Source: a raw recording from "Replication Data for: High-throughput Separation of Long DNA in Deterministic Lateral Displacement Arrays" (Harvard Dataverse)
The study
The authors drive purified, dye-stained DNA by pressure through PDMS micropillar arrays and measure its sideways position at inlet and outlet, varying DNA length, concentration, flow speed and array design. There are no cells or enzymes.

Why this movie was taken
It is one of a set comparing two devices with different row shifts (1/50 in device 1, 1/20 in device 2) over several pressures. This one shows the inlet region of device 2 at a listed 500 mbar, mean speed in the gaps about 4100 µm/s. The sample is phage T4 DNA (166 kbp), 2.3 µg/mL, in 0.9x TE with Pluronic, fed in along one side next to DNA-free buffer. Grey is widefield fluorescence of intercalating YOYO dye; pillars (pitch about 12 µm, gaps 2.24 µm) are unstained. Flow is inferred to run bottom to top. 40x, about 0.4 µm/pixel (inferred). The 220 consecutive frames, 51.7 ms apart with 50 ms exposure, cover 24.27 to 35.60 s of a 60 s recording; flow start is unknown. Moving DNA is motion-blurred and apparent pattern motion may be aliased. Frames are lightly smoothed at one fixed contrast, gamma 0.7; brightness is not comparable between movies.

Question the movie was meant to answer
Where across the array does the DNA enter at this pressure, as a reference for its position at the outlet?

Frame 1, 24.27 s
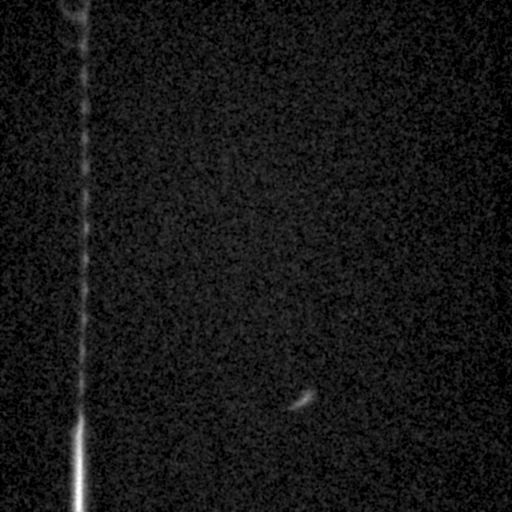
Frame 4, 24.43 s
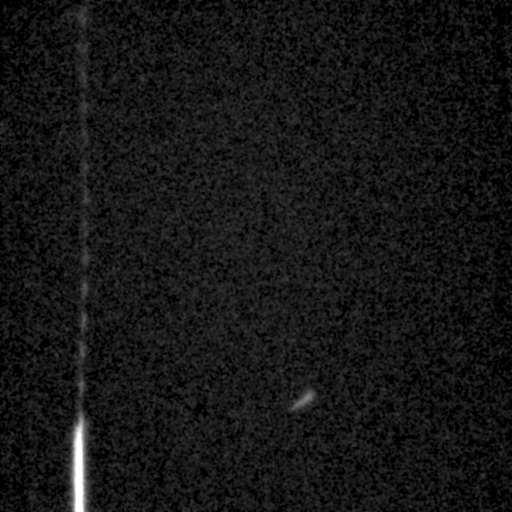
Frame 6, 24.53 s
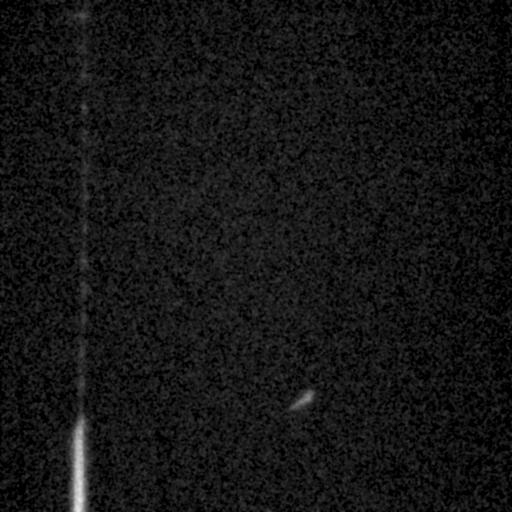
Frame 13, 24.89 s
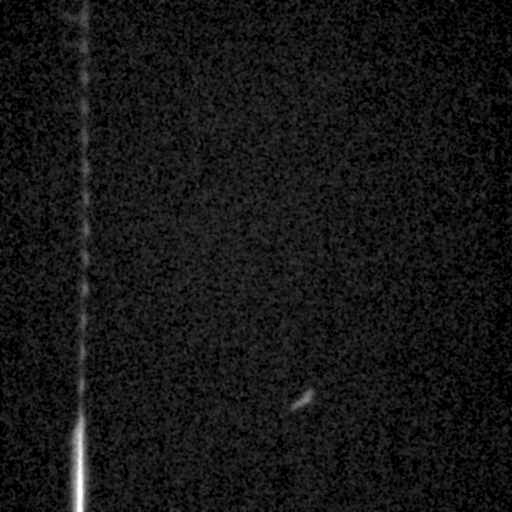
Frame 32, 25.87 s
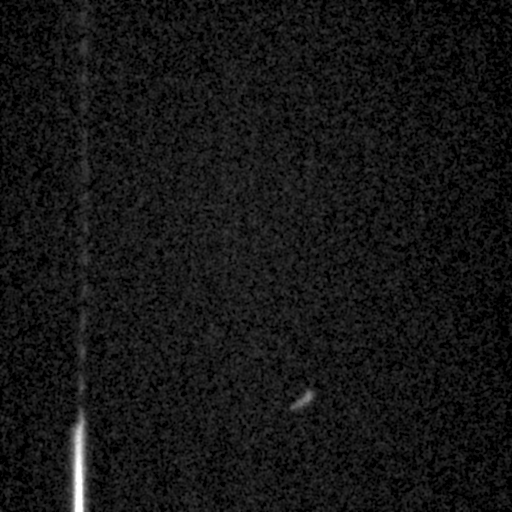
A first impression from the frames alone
A fluctuating DNA hook at one pillar could be a stream split or single chains briefly draped over the post. Seen: faint DNA repeatedly curves round the upstream face of the same pillar, and at 28.15 s it opens into a bright U although the stream there is not unusually rich. The notes found little persistence between frames and no simple scaling with supply. Known: long DNA can hook on posts with two arms trailing downstream, and chains also slow and stretch near an upstream stagnation point. Inference: I favoured zigzag crossing because the signal does not persist, but at millimetres per second a T4 chain several tens of micrometres long could unhook within about one exposure. Lack of persistence therefore does not exclude brief hooking. A hooked chain should light both arms and the upstream arc together, whereas zigzagging chains add mainly the crosswise part and the far arm. Hooking would change the effective size and transit time that sorting depends on.

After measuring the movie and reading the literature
DNA sometimes lingers where its stream meets a pillar
Where a thin stream of long DNA meets a pillar nearly head-on in a sorting chip, 7 of 220 frames show both sides of the pillar and its upstream face lit together, more than the passing stream predicts, so DNA probably lingers there briefly, but whether a molecule is hooked cannot be seen at this frame rate.

Whether a single chain hooks the pillar could not be tested: each 50 ms exposure merges many passages, no single-chain brightness is known, and the pillar is cut by the image edge. What can be said is narrower.

A thin stream of T4 DNA runs up one lane of a tilted array. Over about twelve rows it drifts across its lane, sends a faint branch around the next-to-last visible pillar and a strong one around the last. This is how such an array hands a stream to the next lane. The hook's place is set by geometry, and the steady branch is ordinary crossing, as expected in a device that does not displace T4 even at 170 µm/s.

The fluctuation is more than noise. In 7 of 220 frames, in five bouts, near arm, arc and far arm all rise above what supply predicts; 0.3 would be expected by chance, and a stricter cut leaves 4 against 0.03. Fixed flux shared between arms should make them trade off; they rise together instead (r=0.46), and in frame 76 the extra light equals 1.9 pitches of normal stream. Free passage takes only milliseconds, so I infer that DNA probably lingers there (60%).

Several measurements speak against a strong reading. The correlation falls to 0.07 without the twenty brightest far-arm frames and is 0.26 by rank. Arm persistence (0.31 and 0.22) falls to 0.13 outside two bouts, the arc shows none, and no two full U frames are adjacent. Of 28 far-bright frames only 7 are full U frames. The neighbouring pillar upstream shows neither U events at the stricter cut nor persistence. Slow flow near a stagnation point, already visible as 1.8 times normal mean content, could explain much without hooking (35%).

The one other movie supports slow residence but not hooking. In device 1, sites between pillars, located by geometry alone, keep DNA from frame to frame at 118 of 120 positions on the DNA side and 0 of 444 on the buffer side, with none on the pillars, while lanes anticorrelate. Shapes are unresolved at 10x.

The nearest opened paper is the source itself: it describes long chains spanning pillars with blobs in slow zones. The same group reports DNA accumulating and shedding in stagnation zones at high concentration. What remains is a count at one pillar and a persistence map at a lower concentration: a modest new case of known behaviour. Effects on sorting are untested. Millisecond strobing with shorter DNA and lower pressure would decide it.

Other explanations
1. Stream split plus slow flow at the stagnation point, with no hooking (about 35%). For: mean content at the pillar is 1.8x a normal pitch, so slow flow alone adds light; unequal frames (5 far-bright with dim near arm) fit splitting. Against: steering should show upstream, but stream centroid predicts neither arm (r=-0.08, 0.00); that test is weak because the centroid is noise-limited. Slowing of chains near the stagnation point shades into (b) and cannot be separated from it here.
2. Supply pulses or clumps (about 5%). Against: upstream nodes correlate about 0.8 with one another but about 0.1 with the far arm.
3. A snag or debris on this pillar: not excluded; no fixed bright object is seen, and the crossing row already explains the place.
4. Elastic dead-zone accumulation and shedding: possible (De in the thousands), but no swirl or periodicity is resolved.
5. Noise, lamp flicker, edge smoothing: unlikely for the U frames (mirror control 1 of 220 at z=1.5 and 0 at z=2; y=3-9 alone gives r=0.46).

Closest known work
Nearest: PMC9611613 (opened; source). Same DNA and arrays; chains spanning pillars and slow-zone blobs described. Left as new: only that, at the crossing pillar, both arms light together beyond supply in 7 of 220 frames, and that inter-pillar pockets in device 1 keep DNA between frames at this concentration.
PMC10893274 (passages opened; same group): DNA accumulates and sheds in stagnation zones and vortices between pillars of quadratic arrays, at high concentration. Same location class; differs in being a collective, concentrated regime.
PMC10603618 (passages opened): vortex pairs between pillars and waves in viscoelastic DNA flow; differs likewise.
PMC5430964 (abstract only): DNA adsorption and hopping between attractive posts, not flow hooking.
Electrophoretic DNA-post hooking and DLD zigzag theory are recalled leads, not opened; searches returned no open paper on hooking at pillars in pressure flow, which is weak evidence of absence.

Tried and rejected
Stream wander upstream: no correlation, weak test. Supply pulses: do not predict far arm. Delayed release: near arm vs previous-frame supply r=0.04, which also speaks against a simple leaky store. Equivalent necks at ten upstream rows: lag-1 -0.14 to 0.08 against 0.27 here. Same tests at the pillar one row upstream: no full U at z=2, lag-1 0.08 and 0.01, near-far r 0.24, so the effect is not shown at a second 40x pillar. Single-chain intensity steps: no calibration, continuous histogram. Device 1 pockets first chosen by high lag-1 (circular) were replaced by sites located from pillar geometry.
Could processing make it? Frames are consecutive raw frames with mild smoothing and fixed contrast; gamma was inverted, black clipping remains. Smoothing in space cannot link frames or both arms 20 px apart. The 50 ms exposure does average many passages, so it can merge separate chains on either side into one apparent U: this is the main way the shape could mislead. The 11.3 s excerpt limits the number of events, and the frame edge cuts the pillar.

